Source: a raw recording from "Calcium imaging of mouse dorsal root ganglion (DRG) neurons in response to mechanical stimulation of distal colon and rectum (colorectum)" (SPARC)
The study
The authors remove mouse colorectum with its spinal nerves and T12 to S1 ganglia still attached, keep it in warm Krebs solution, and image ganglion neurons while the colorectum receives mechanical and then chemical stimuli, to characterize the afferents and map where they lie.

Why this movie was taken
It is one of many recordings collected across ganglia, animals and stimuli; nobody chose it for what it shows, and it may be uneventful. Mouse 20200617 is male, 20.8 weeks, zymosan group. From the file name the stimulus is probably graded distension (15 to 60 mmHg); onset times are not recorded. VGLUT2 sensory neurons express GCaMP6f (brighter when calcium rises); only a small share of a ganglion's neurons serve the colon. Widefield. Top: fluorescence as deposited, reduced in size. Bottom: same field, aligned, showing local rise over baseline relative to surroundings (black none, white 4%), lightly smoothed; it hides field-wide changes, and movement, focus shifts or debris can light it up. Rings or crescents there are probably dust. 175 frames, 0 to 34.8 s, one in 12 of 2100 kept, so brief events can be missed; the record's frame rate does not fit this file. Scale unknown.

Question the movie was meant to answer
Does calcium change in any neurons of this ganglion during the recording, and if so, which ones, when and for how long?

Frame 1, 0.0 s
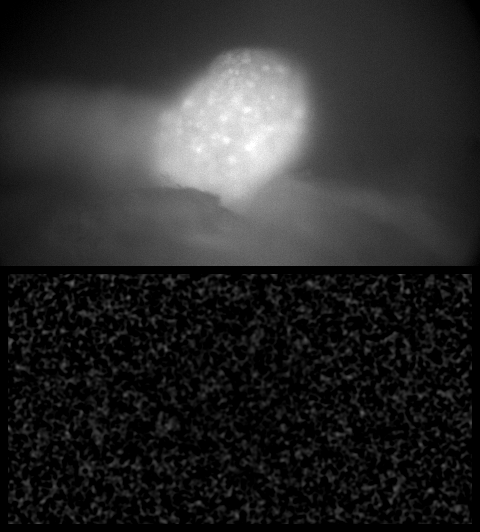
The T12 dorsal root ganglion holds the cell bodies of sensory neurons, each with one axon that splits, one branch running to the periphery and one to the spinal cord. A few of these neurons probably end in the colorectal wall, reached through the splanchnic nerves, whose cell bodies lie in T10 to L1 ganglia [PMC6288476]. When distension stretches such endings, mechanically gated channels depolarize them. If spikes travel up the axon and invade the cell body, voltage-gated calcium channels open there and GCaMP6f brightens quickly, then fades over a second or two as calcium is cleared and the sensor unbinds. Zymosan inflames the colon and in other work sensitizes its afferents, so thresholds here may be low.

At the start most of the ganglion looks to be at rest. Its VGLUT2 neurons fill the bright oval, many resolved as separate round cell bodies over a haze from deeper, out-of-focus cells, and the dimmer band leaving one side is probably nerve or root. The brightest cells are not necessarily active: steady brightness also reflects sensor expression, resting calcium and depth. In the change map the resolved cell bodies stay at speckle level, slightly weaker than in the cell-free field. The one exception is a faint, broad patch at the margin where the nerve or root joins, which could be a deep neuron whose calcium is already raised; this first frame is too noisy to say. Small or field-wide calcium changes could still go undetected.

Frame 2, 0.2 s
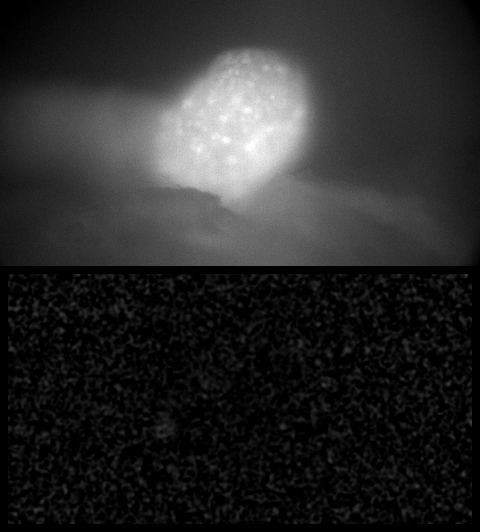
The ganglion's resolved neurons still appear to be at rest. Over these 0.2 s none of those cell bodies brightens on its own, and the change map over them stays slightly below the speckle of the cell-free surroundings. A strongly firing neuron would probably show by now as a compact, cell-sized rise, so any colonic afferents among them are either not yet driven or too weakly active to detect.

The one candidate is the faint, diffuse patch at the ganglion's margin, on the side where the probable nerve or root joins, which is still present at roughly 0.6% over baseline. The patch is nearly twice as wide as a sharp cell body, as expected if a deep, blurred neuron already has raised calcium. It sits on a brightness edge, but the ganglion as a whole hardly moves, so a sideways shift is too small to explain it; a local change in focus remains possible. A decay fixed in place would favour calcium.

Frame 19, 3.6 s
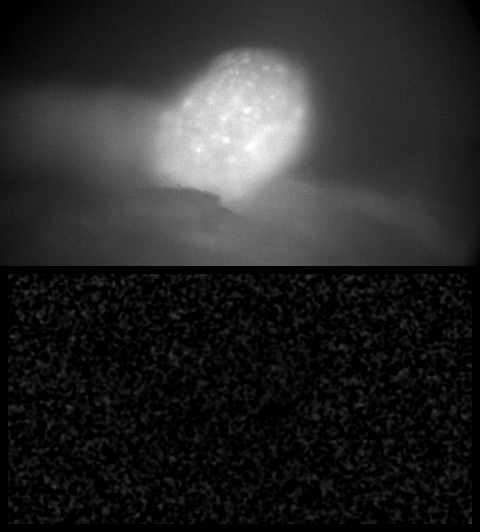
One neuron near the margin where the probable nerve or root joins was probably finishing a weak calcium transient, while the rest of the ganglion stayed at rest. The faint patch there persists in place at about 0.6% over baseline until roughly 1.4 s, falls to half by about 1.8 s and has sunk into the speckle by about 2.4 s, where it remains. This fixed fade comes without matching signals along other edges or around the bright cell bodies, and while the ganglion as a whole hardly moves, so calcium in a deep, blurred neuron is the better reading. A local focus change is still possible, because the patch is very faint and sits on a brightness edge.

If it is calcium, a hold followed by a decay of about a second would fit a few spikes, then clearance and sensor unbinding. Its onset was not seen, and nothing here ties it to distension; it could be spontaneous. No resolved neuron brightens through 3.6 s.

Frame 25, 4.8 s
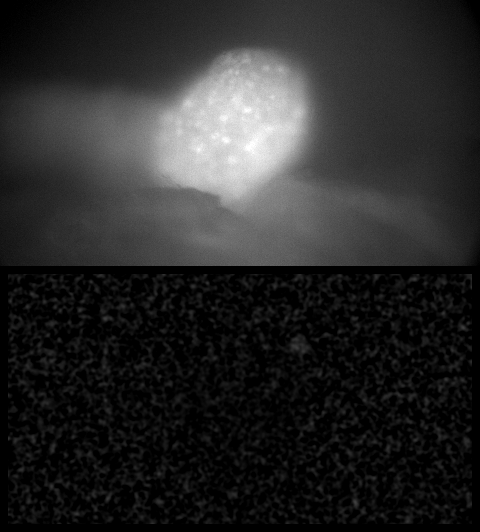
One neuron, probably deep or out of focus at the ganglion margin opposite the nerve or root, appears to begin a weak calcium rise. The change map shows nothing there at 3.6 s, a faint patch by 4.0 s, and a more compact one that builds to about 4.6 s and holds to 4.8 s, at nearly 1% over baseline. It stays in place while the rest of that edge remains at speckle level and the ganglion hardly moves, which favours calcium over whole-ganglion movement. A local shift or focus change on this steep edge is still possible.

A climb over nearly a second would fit several spikes whose calcium entry outpaces clearance. Haze from other cells probably dilutes the signal, so its small size need not mean weak firing. This is a different site from the earlier faint patch, which does not return, and no sharply resolved neuron joins in. Distension could be driving it, but without an onset time spontaneous firing is equally open.

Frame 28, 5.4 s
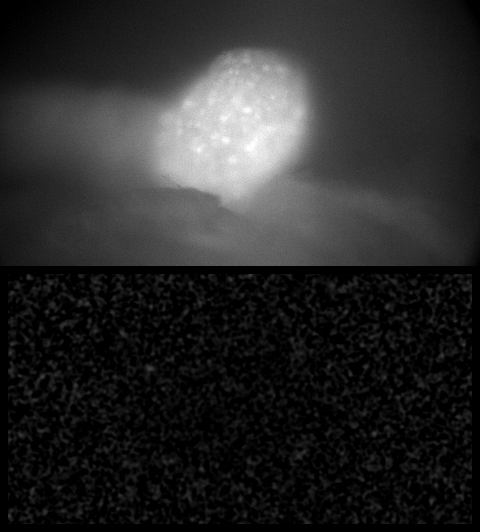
The neuron at the margin opposite the nerve or root appears to be ending its weak calcium rise. Its patch is still clear at 4.8 s, loosens and dims through 5.0 and 5.2 s, and by 5.4 s barely stands out from the speckle, all in the same place. The signal therefore stays above half its peak for about 1.3 s, from 4.0 to about 5.3 s, and a small residue is still fading at 5.4 s. That shape would fit a brief burst of spikes that then stopped, leaving pumps and buffers to clear calcium while GCaMP6f unbinds. It argues against a cell firing steadily through a maintained distension, although a small local movement or focus change that reversed could look similar.

A tiny, faint spot shows at 5.2 and 5.4 s near where the probable nerve or root joins. It barely exceeds the speckle, and it lies outside the cell-filled oval, so I would not call it activity. No resolved neuron brightens.

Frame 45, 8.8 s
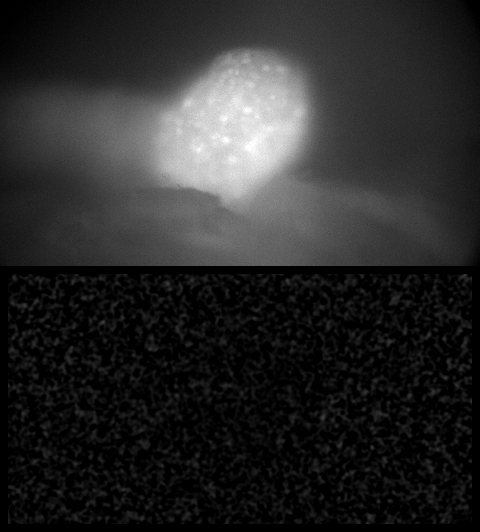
The ganglion's neurons appear to stay at rest for these 3.4 s, apart from the last of one decay. No resolved cell body brightens, and the change map over the ganglion remains at speckle level, slightly weaker than in the cell-free field. The neuron at the margin opposite the nerve or root finishes fading by about 6 s and does not fire detectably again, so its rise near 4 to 5 s stands as a single brief episode, neither sustained nor repeating so far. The tiny spot near where the nerve or root joins is gone by 6.0 s without growing, so it was probably noise.

If the colon is being distended now, the afferents in view are either below threshold, have adapted, or fire too sparsely to raise calcium in the cell body visibly. It is equally possible that no stimulus is being applied, or that few of these T12 neurons serve the colon. A slow or ganglion-wide calcium change would not show in this map.

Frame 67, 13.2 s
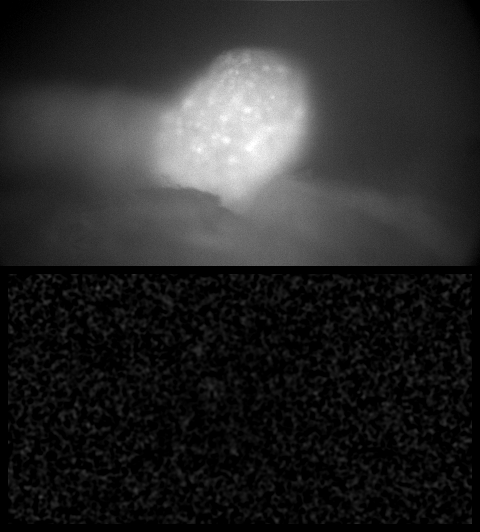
One neuron inside the ganglion, toward the side where the probable nerve or root joins, now gives the clearest calcium transient so far. The change map shows nothing there at 10.2 s, then a compact, cell-sized spot that climbs from about 10.6 s to a peak of roughly 1.3% at 11.4 s, halves by about 12.3 s and leaves only a trace at 13.2 s. This spot is sharper than the earlier patches and lies away from the ganglion's steep outer edge, so calcium in a fairly shallow neuron is much more likely than movement. A fast rise with a decay of one to two seconds fits a few spikes, perhaps only one: in similar recordings a single spike's GCaMP6f signal returns to baseline in 1 to 2 s [PMC6513768].

A broader, fainter patch appears deeper within the ganglion by 12.4 s and is clearest near 13.0 s, at about 0.4 to 0.5%. It had begun to build before the first cell faded, from about 11.5 s, so the two overlap. Its blur suggests an out-of-focus second neuron beginning to fire, though it only modestly exceeds the speckle. Two cells active together could reflect distension recruiting afferents, though spontaneous firing remains equally possible.

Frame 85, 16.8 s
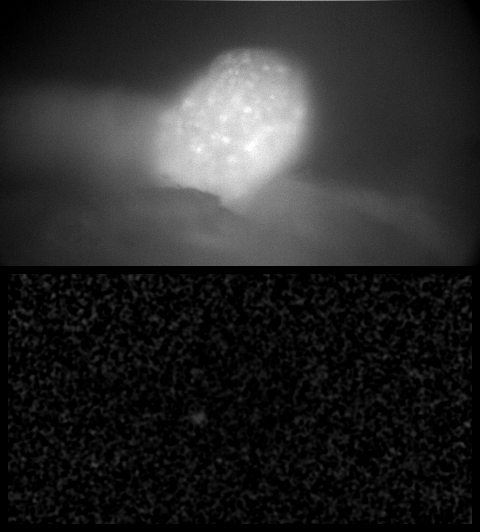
One sharply resolved neuron, on the side where the probable nerve or root joins and close to the tissue beneath the ganglion, now appears to start a calcium rise. It lies next to the cell that fired near 11 s. The change map shows next to nothing there at 15.4 s, a small spot by 15.8 s and a compact, cell-sized one at 16.8 s, about 1% over baseline. It overlies one of the steadily bright cell bodies, while equally bright neighbours stay dark, so calcium entry during firing is more likely than whole-ganglion movement. The signal jumps at 16.0 s, sags slightly, then climbs again from 16.6 s, which suggests an early spike or two followed by further firing; the decay has not been seen.

The broader patch from 13.2 s dips near 13.8 s, recovers to a similar height around 14.6 s and fades by about 15.5 s. A raised signal at one site for roughly four seconds, well inside the ganglion, makes a deep, blurred neuron firing weakly the likeliest reading. Two neighbouring sites thus become active one after the other, which could be spontaneous firing or staggered recruitment of afferents, and nothing yet suggests a synchronized response to distension.

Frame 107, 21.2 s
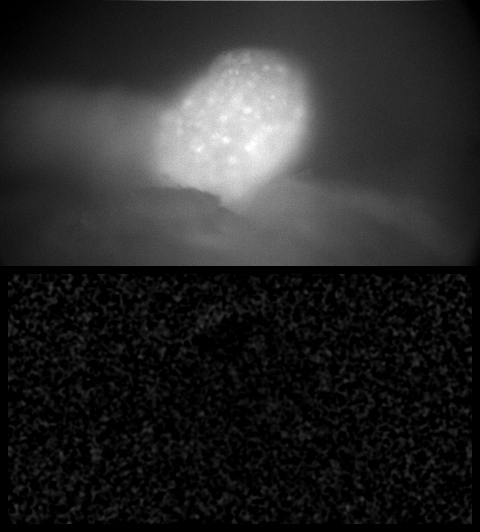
The sharply resolved neuron completes the strongest and longest calcium transient so far. Its spot keeps building after 16.8 s, stays near its peak of roughly 1.3 to 1.5% from 17.6 to about 18.9 s, falls to half by 19.5 s and is lost in the speckle by about 20.6 s. This fixed rise and fall over one cell body, lasting nearly five seconds from 15.8 s, makes calcium much likelier than movement. The climb and plateau outlast what a single spike should produce, so the cell probably fired repeatedly for two to three seconds, then stopped and cleared its calcium over the next one to two. That could be a brief afferent discharge during distension or a spontaneous burst; the missing onset time leaves both open.

At 21.2 s a faint, broad band appears along the margin at the ganglion's far end from the underlying tissue, with an unusually dark zone just inside it. This paired edge pattern appears abruptly and fits a slight tissue or focus jolt better than neurons firing.

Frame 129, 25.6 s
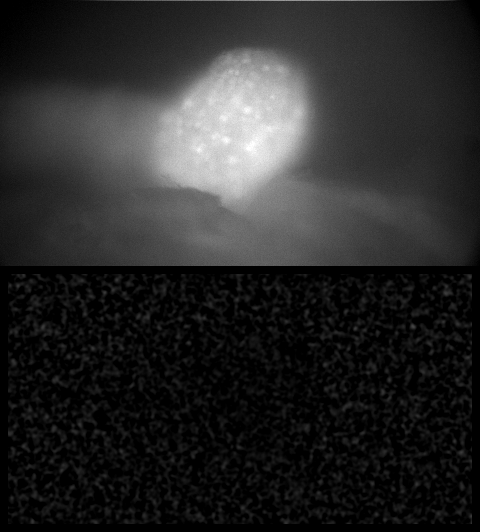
The ganglion's neurons return to rest and stay there for these 4.4 s, with no resolved cell body showing a cell-sized rise. The neuron that gave the strong, nearly five-second transient does not fire detectably again in this time. Its calcium has evidently fallen back near baseline, as expected once spiking stops and pumps and buffers catch up.

The paired edge pattern at the ganglion's far margin is gone by 21.6 s, within about half a second, which supports a brief tissue or focus jolt over neurons firing. If distension is being held, no visible afferent is firing strongly throughout it; adaptation, subthreshold stretch or no stimulus would all fit.

The ganglion as a whole does not brighten either: its mean fluorescence declines slowly, much as the cell-free field does, as bleaching or fading illumination would produce. Sparse spikes in single cells could still be missed.

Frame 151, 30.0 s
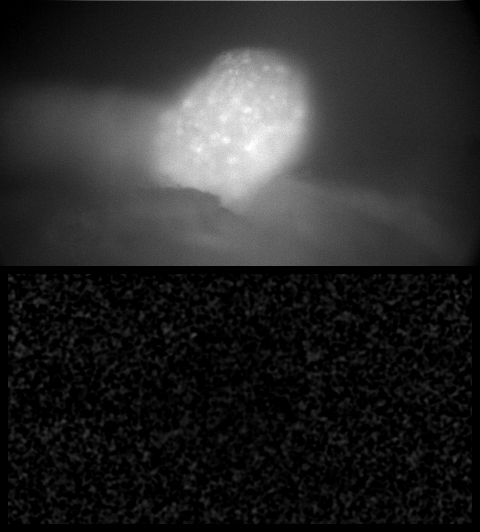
The neuron that fired near 11 s appears to fire again, more weakly. Its signal lifts at about 27.4 s, dips near 28.3 s and rises again to roughly 0.5% over baseline from 29.2 s, where it still stands at 30.0 s. In any one frame of the change map the spot hardly clears the speckle, but it persists at that same cell-sized site for over two seconds while no other part of the ganglion rises as much. A low, uneven signal of this length would fit a few widely spaced spikes, each partly cleared before the next. It is about a third the size of the cell's first transient, so I would call it probable rather than certain.

The bright neighbour that gave the nearly five-second transient stays silent, and no other resolved cell body shows a cell-sized rise. At 30.0 s a very faint, loose patch appears at the margin opposite the nerve or root, near the weak rise of 4 to 5 s. A comparably bright speck lies just outside the ganglion in the same frame, so I would not call it activity.

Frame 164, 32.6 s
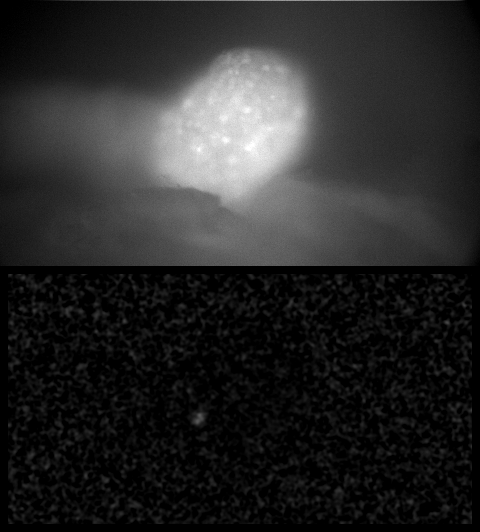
The sharply resolved neuron on the nerve or root side, close to the tissue beneath the ganglion, fires again. The change map shows nothing clear there at 31.2 s, a faint spot by 31.6 s, and a clear, cell-sized one at 32.2 s that still builds slightly to 32.6 s, a little over 1% over baseline. It overlies the same steadily bright cell body as the nearly five-second transient, while its bright neighbours stay dark. A rise over roughly a second suggests repeated spikes bringing in calcium faster than it is cleared; no decay is visible yet.

The cell has now fired at least twice, with onsets about 16 s apart. Its weaker neighbour, raised from about 27.4 s, holds until about 30.5 s and fades by 31.4 s, just as this cell begins. The same order was seen earlier, when the neighbour fired near 11 s and this cell from 15.8 s. Ongoing spontaneous bursting, a colonic contraction or another distension step could explain the repeat, and two events do not establish a rhythm. The faint patch at the opposite margin did not grow after 30.0 s, so it was probably noise.

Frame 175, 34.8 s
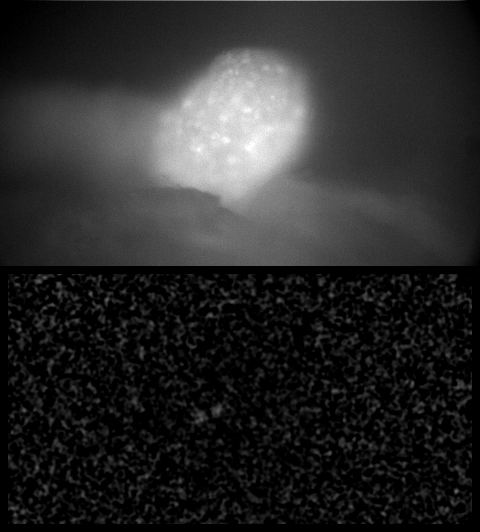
The sharply resolved neuron near the underlying tissue sustains its second discharge until the recording ends, with only a slight fall. Its spot stays compact and fixed, is strongest around 33.4 s at roughly 1.5%, and still holds about three quarters of that at 34.8 s. Raised for over three seconds since 31.6 s, it resembles the first transient in site and size, which favours a repeated burst of spikes over movement. The final drop is less certain, because speckle increases across the whole field in the last frame, so clearance may not have begun.

A second neuron, just deeper in the ganglion, appears to start firing in the last half second. Its spot is faint at 34.4 s, clearer at 34.6 s and about 1% over baseline at 34.8 s, growing in one place about two cell widths from the first. The build-up over three frames makes noise unlikely, but the recording stops before its peak or decay.

Overall, three neighbouring neurons give compact signals: one near 11 s and weakly near 27 to 31 s, the bright one at about 16 to 20 s and from 31.6 s, and this last one. Without stimulus times, none can be identified as a colonic afferent.

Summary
The T12 ganglion holds sensory cell bodies whose spikes open voltage-gated calcium channels, so GCaMP6f brightens during firing and fades as calcium is cleared. Most resolved neurons showed no detectable local calcium rise, and activity was sparse and weak, about 0.5 to 1.5% over baseline. The ganglion as a whole did not brighten; it dimmed slowly by about 2%, as the background did.

Probable deep neurons gave faint, blurred signals at the nerve or root margin (0 to about 2.4 s), at the opposite margin (3.8 to about 6 s) and inside the ganglion (about 11.5 to 15.5 s). Three neighbouring cells on the nerve or root side gave compact signals. The first rose at 10.6 s, peaked at 11.4 s and probably fired again, weakly, from 27.4 to 31.4 s. The second, a bright cell, rose from 15.8 s, plateaued from 17.6 to 18.9 s and recovered by about 20.6 s, then rose again from 31.6 s, peaked near 33.4 s and was still raised at 34.8 s. The third began to rise at 34.4 s. Long holds probably reflect repeated spiking. All durations depend on an uncertain frame rate: an earlier study of this type recorded at 100 frames per second [PMC6513768], which would make this file about 21 s long and every interval two fifths shorter.

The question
Largely answered for which cells and when: calcium very probably changes in two neighbouring neurons, one at 10.6 to about 13 s, the other at 15.8 to about 20.6 s and from 31.6 s to the end. Frames at 11.4, 17.6 to 18.8 and 33.4 s show them best; 25.6 s shows the quiet between. The signals are fixed and cell-sized, equally bright neighbours stay dark, and the ganglion moves too little to produce them. A third neuron probably starts at 34.4 s, and the first cell probably repeats at 27.4 to 31.4 s. In a companion recording of this ganglion, probably at another focal depth, the sites of these three cells light up again, and a strongly active cell lies close to the blurred patch of 11.5 to 15.5 s, which supports all four as neurons.

The two margin signals are only candidates. Very brief changes could be missed. Without stimulus times, the movie cannot show whether any cell responds to distension.

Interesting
1. The first compact cell starts four to five seconds before the bright one, twice (10.6 then 15.8 s; 27.4 then 31.6 s), and also fires earlier in the companion distension recording. They could have different thresholds to one rising stimulus, follow colonic contractions, or coincide by chance. I am fairly confident of the order, less so of the weak second event, and not of any cause. Recordings with synchronized pressure, then cutting the nerve to the colon, would separate these explanations.

2. The three compact cells lie within a few cell widths of each other. This could be chance, a cluster of neurons serving the same target, or coupling through satellite glia, which rises in mouse ganglia after another form of colonic inflammation [PMC4602093]. Confidence is low, since the cells fire mostly in turn and not together. Retrograde labelling from the colon, and testing whether the pattern survives gap-junction blockers, would help.

3. The bright neuron is also active in the companion recording made during mucosal shear. It could be an afferent sensitive to both stimuli or a spontaneously active cell, perhaps made more excitable by inflammation. Confidence that it is active in both is high, and that it serves the colon is low. Recordings without any stimulus, before and after zymosan, would test it.

